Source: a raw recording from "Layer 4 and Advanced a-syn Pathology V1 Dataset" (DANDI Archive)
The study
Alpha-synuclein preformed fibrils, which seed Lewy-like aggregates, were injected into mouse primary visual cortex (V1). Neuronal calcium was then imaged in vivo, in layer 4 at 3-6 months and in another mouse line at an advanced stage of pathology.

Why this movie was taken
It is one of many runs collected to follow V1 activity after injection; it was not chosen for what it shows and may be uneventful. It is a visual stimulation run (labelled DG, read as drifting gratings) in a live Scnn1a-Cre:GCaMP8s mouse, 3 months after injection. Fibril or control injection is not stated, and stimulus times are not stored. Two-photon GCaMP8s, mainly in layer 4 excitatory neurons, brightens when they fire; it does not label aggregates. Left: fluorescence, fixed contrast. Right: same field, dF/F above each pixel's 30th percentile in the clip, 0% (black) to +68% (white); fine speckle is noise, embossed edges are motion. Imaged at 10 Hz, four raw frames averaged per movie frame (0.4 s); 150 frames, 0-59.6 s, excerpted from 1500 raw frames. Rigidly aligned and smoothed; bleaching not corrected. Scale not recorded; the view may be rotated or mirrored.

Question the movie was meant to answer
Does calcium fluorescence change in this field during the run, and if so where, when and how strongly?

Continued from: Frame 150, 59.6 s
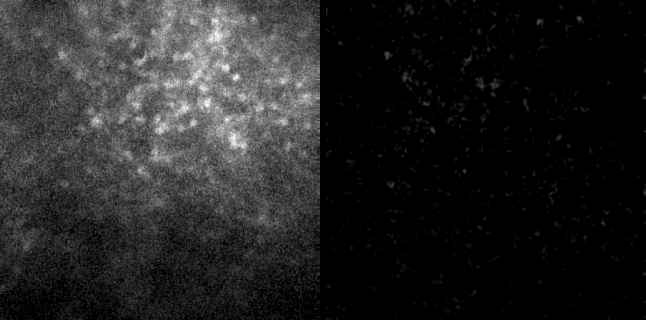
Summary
Layer 4 excitatory neurons of V1 receive thalamic and local cortical input; when they spike, calcium enters and GCaMP8s brightens. Here firing was sparse and turned over among a few cells, mostly in the well-labelled cluster, and the same cells came back. Clear bursts came from a cluster cell at 6.4 s, one member of an adjacent pair near 11 and 35.6 s, and a cell at 19.2-20.0 s that probably returned at 52.0 s. Another cell fired at 20.8, 24.0 and 42.4-45.6 s, the last time with a partner, and one fired at 29.2, 32.0, 35.6 and 56.0 s. A scattered ensemble peaked at 52.0-53.2 s, and the field was nearly silent at the end. Bursts that outlasted field-wide dimming or left a sharp neighbour unchanged support real spiking. A shared signal of roughly 10-20% repeatedly rose and then fell, often by 11-19 points within 0.4 s, by about the same fraction in cluster and dark region. Labelled bodies kept their contrast through these falls, on average changing by about 2% while the haze lost about 15%. That argues against refocusing or illumination change as the main cause and points to diffuse neuropil and out-of-focus signal.

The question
The movie answers this partly. Fluorescence does change: individual cluster and outer-edge neurons rise about 50% to at least 65% (the display limit) above baseline for roughly one to three seconds. The single cell at 19.6 s is a clear example; 8.0 s shows briefer activity, 34.4 s outer-edge activity surviving a field-wide drop, and 59.6 s near silence. Frames at 29.2 and 43.2 s also show strong bursts. A small body in the dark region is active twice, near 12 and 37 s, although poor labelling limits detection there. The diffuse field-wide changes are probably neuropil calcium, but their trigger is not recorded. Without stimulus times, treatment or a control, visual responses and fibril effects cannot be judged.

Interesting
First, field-wide dips recur about every four seconds through much of the clip (for example 2.4, 6.8, 18.4, 22.4, 26.4, 30.4, 34.4, 38.8, 46.8, 50.4 and 54.4 s). In this clip alone that rhythm is not beyond chance, but brightness in six drating-run recordings from four mice of the dataset shares a component at 4.0 s, which none of 1,000 simulated sets without a set rhythm matched. A stimulus cycle is the simplest explanation, and V1 neuropil is known to follow gratings and to fluctuate coherently over at least 200 µm (PMC5519560); a shared acquisition rhythm is not excluded. Confidence in the rhythm is high, in its cause moderate. Test: align neuropil traces with stimulus logs, pupil and running.

Second, adjacent cluster neurons often behaved differently: one member of the pair fired near 11, 28 and 35.6 s while its sharp neighbour rose half as far or less. This fits the mixed orientation preferences of neighbouring cells known in mouse V1 (PMC5078743), or unequal excitability. Confidence is moderate. Test: map each cell's tuning over repeated trials with neuropil subtraction.

Third, burst length differed between cells: the two co-active neurons stayed high for about two to three seconds and then fell together within about a second (45.6-46.8 s), while another cell lost half its excess within 0.4 s after 33.2 s. Sustained spiking is likelier than slow calcium clearance, and motion may have steepened the fast fall. Confidence is low to moderate. Test: paired electrophysiology, compared between fibril and control mice with aggregate staining.

